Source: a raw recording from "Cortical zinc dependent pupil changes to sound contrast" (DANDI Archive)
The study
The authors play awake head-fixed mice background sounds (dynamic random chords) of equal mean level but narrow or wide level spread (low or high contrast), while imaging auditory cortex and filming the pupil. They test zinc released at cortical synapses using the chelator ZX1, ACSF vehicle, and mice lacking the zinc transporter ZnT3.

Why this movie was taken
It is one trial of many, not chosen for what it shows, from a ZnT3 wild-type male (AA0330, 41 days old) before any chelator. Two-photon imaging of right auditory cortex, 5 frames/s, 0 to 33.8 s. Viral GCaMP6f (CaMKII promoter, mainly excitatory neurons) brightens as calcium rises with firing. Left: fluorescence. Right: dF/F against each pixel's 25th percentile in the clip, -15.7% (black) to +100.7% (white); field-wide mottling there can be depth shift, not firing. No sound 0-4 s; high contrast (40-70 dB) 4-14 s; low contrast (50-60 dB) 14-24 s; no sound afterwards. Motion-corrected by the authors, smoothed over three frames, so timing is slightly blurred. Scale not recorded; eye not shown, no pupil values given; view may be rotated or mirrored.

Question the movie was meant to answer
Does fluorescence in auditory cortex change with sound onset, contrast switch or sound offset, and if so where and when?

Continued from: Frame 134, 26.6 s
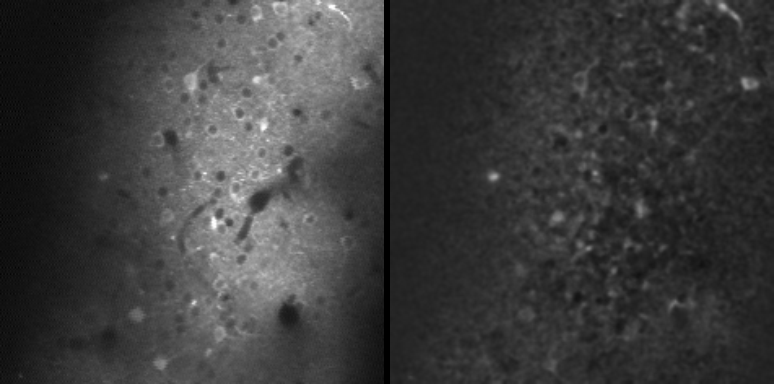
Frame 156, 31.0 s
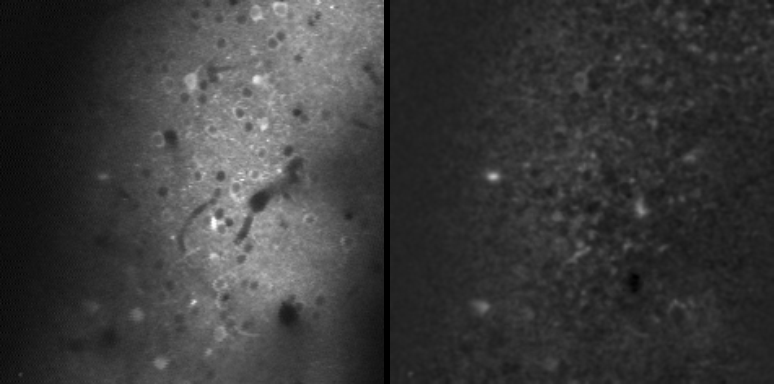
Two excitatory neurons at the left, weakly labelled and well separated, probably fire during the silence, too late for a simple offset response. The lower-left one is near baseline at 27.4 s, barely visible at 28.0 s and intensely bright in dF/F by 28.6 s, then fades through 31.0 s. This steep rise and slower decline fit a short burst followed by calcium clearance. The small cell above it dips at about 27.4 s, then climbs to a peak near 30.0 s and dims, suggesting repeated or prolonged firing. A ringed neuron lower in the field, the one that peaked near 2.2 s, also flickers up to about 31% at 27.6 s and is nearly down again by 28.2 s. Their different time courses point to sparse, cell-specific activity.

A depth shift probably explains the dip at 27.4 s: mottling strengthens, dF/F rises over the central vessel, and the hazy soma beside the curved vessel brightens with it. It may also add to the ringed neuron's flicker. The right-edge soma fades from about 27.6 s and is gone by 29.6 s. Below the central vessel, a soma-sized patch sinks under its baseline, perhaps a formerly active neuron now quiet or out of focus. No sustained field-wide change follows offset beyond the slightly raised neuropil already present before it.

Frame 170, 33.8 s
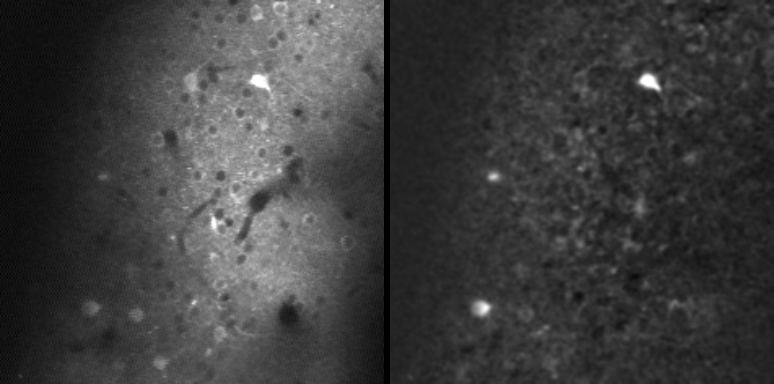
An excitatory neuron in the upper field probably fires a strong burst more than 9 s after the sound ended, too late for a simple offset response. This small, filled soma is weakly raised at 32.8 s but saturates dF/F by 33.4 s and stays there at 33.8 s. A process from its lower pole and an oblique fibre nearby, probably its dendrites, brighten too. The fibre is already fading at 33.8 s, consistent with thin processes clearing calcium faster, though the soma is beyond the display range, so its own decline could be hidden. The lower-left neuron brightens again near 31.6 s, dims, then rises sharply between 33.4 and 33.8 s, suggesting a second and third burst. The small cell above it keeps fading, then brightens modestly at the end, with firing or focus possible.

Short processes near the elongated cell and central vessel flash at 32.4 s, lose about half their brightness by 32.8 s and are gone by 33.4 s. Such brief, local events fit calcium in dendrites or axons. The dark patch below the central vessel weakens and deepens together with the surrounding neuropil, favouring changing focus over a quiet neuron.

Overall, strong sparse firing occurs with and without sound; no field-wide response clearly follows onset, switch or offset.

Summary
Excitatory neurons in auditory cortex share sound information through glutamatergic synapses, many of which also release zinc in other work. This trial has no zinc manipulation, so it shows only baseline activity. GCaMP6f calcium shows sparse, staggered firing in individual neurons. Several fire before any sound (0–4 s), while the tissue is nearly still. Two ringed neurons brighten by 4.6 s, just after sound onset: one is brief, while the other, below the central vessel, stays active to about 6 s. This second cell probably fires again near 7.4 s, 14.8 s and 21.0–23.6 s.

The tissue starts to drift at sound onset and jumps in depth at 6.2–6.8 s, probably because the mouse moves. It shifts again by 9.2 s, when somata and some vessels are replaced by other tissue, and largely returns by 15.0 s. A hazier soma low in the field, weakly raised before the switch, gains calcium during low contrast, mostly at 17.0–17.8 s and 20.6–23.2 s. Both lower cells dim together from sound offset at 24.0 s. Left-side neurons then brighten from about 25.2 s, and a strong burst fills the upper soma by 33.4 s, in silence.

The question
The movie answers partly. No clear field-wide response follows onset, switch or offset. Neuropil dims by about 4% over the 1.6 s after onset, rises nearly 3% after the switch while the tissue is still refocusing, and rises about 2% at offset, when the tissue shifts again. In a trial from another mouse of this study, neuropil rises about 5% within half a second of onset, so a response that large would have shown here. The depth shift from 6.2 to about 15 s could hide a weaker one at the switch. Single cells do change near each event. Two ringed neurons brighten at 4.4–4.6 s. The neuron below the central vessel rises from 14.2 to 15.4 s, but it also rises at 7.4 s and 21.0 s without a switch. It and the soma lower down fall by half within about 0.4–0.6 s of offset and are near baseline by 25.8 s, and branches at the upper right light up from 24.2 s. Similar events occur in silence, so one trial cannot show that sound caused these. It also cannot compare contrasts or test zinc.

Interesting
1. The neuron below the central vessel brightens repeatedly during both contrasts, is near baseline in the silence before the sound, and falls at offset together with the soma lower down. It may prefer certain chords, or need sound to keep firing. Confidence is low to moderate, because depth also shifts at onset and offset. Aligning its activity to the chord sequence over repeated trials would test this.

2. The upper filled soma and the lower-left neuron are bright before onset, faint or lost through most of the sound, and strongly active again in the late silence. Sound, or a related state, may suppress some cells while driving others. Confidence is low, because both begin to decline at about 3.0–3.2 s, before the sound, and depth changed later. Trials with silent controls, a second structural label for depth, and pupil and locomotion records would separate these.

3. Thick branches at the upper right are bright at 0.0 s, and branches there light up again at 24.2–25.4 s and 26.0 s, with no parent soma identified. The sets at 0.0 and 26.0 s are alike and the one between differs, so two neurons' dendrites probably share the area. These may be dendritic calcium events from cells outside the plane. Confidence is moderate to high for activity, low for its origin. Fast volumetric imaging of branch and soma together would test this.

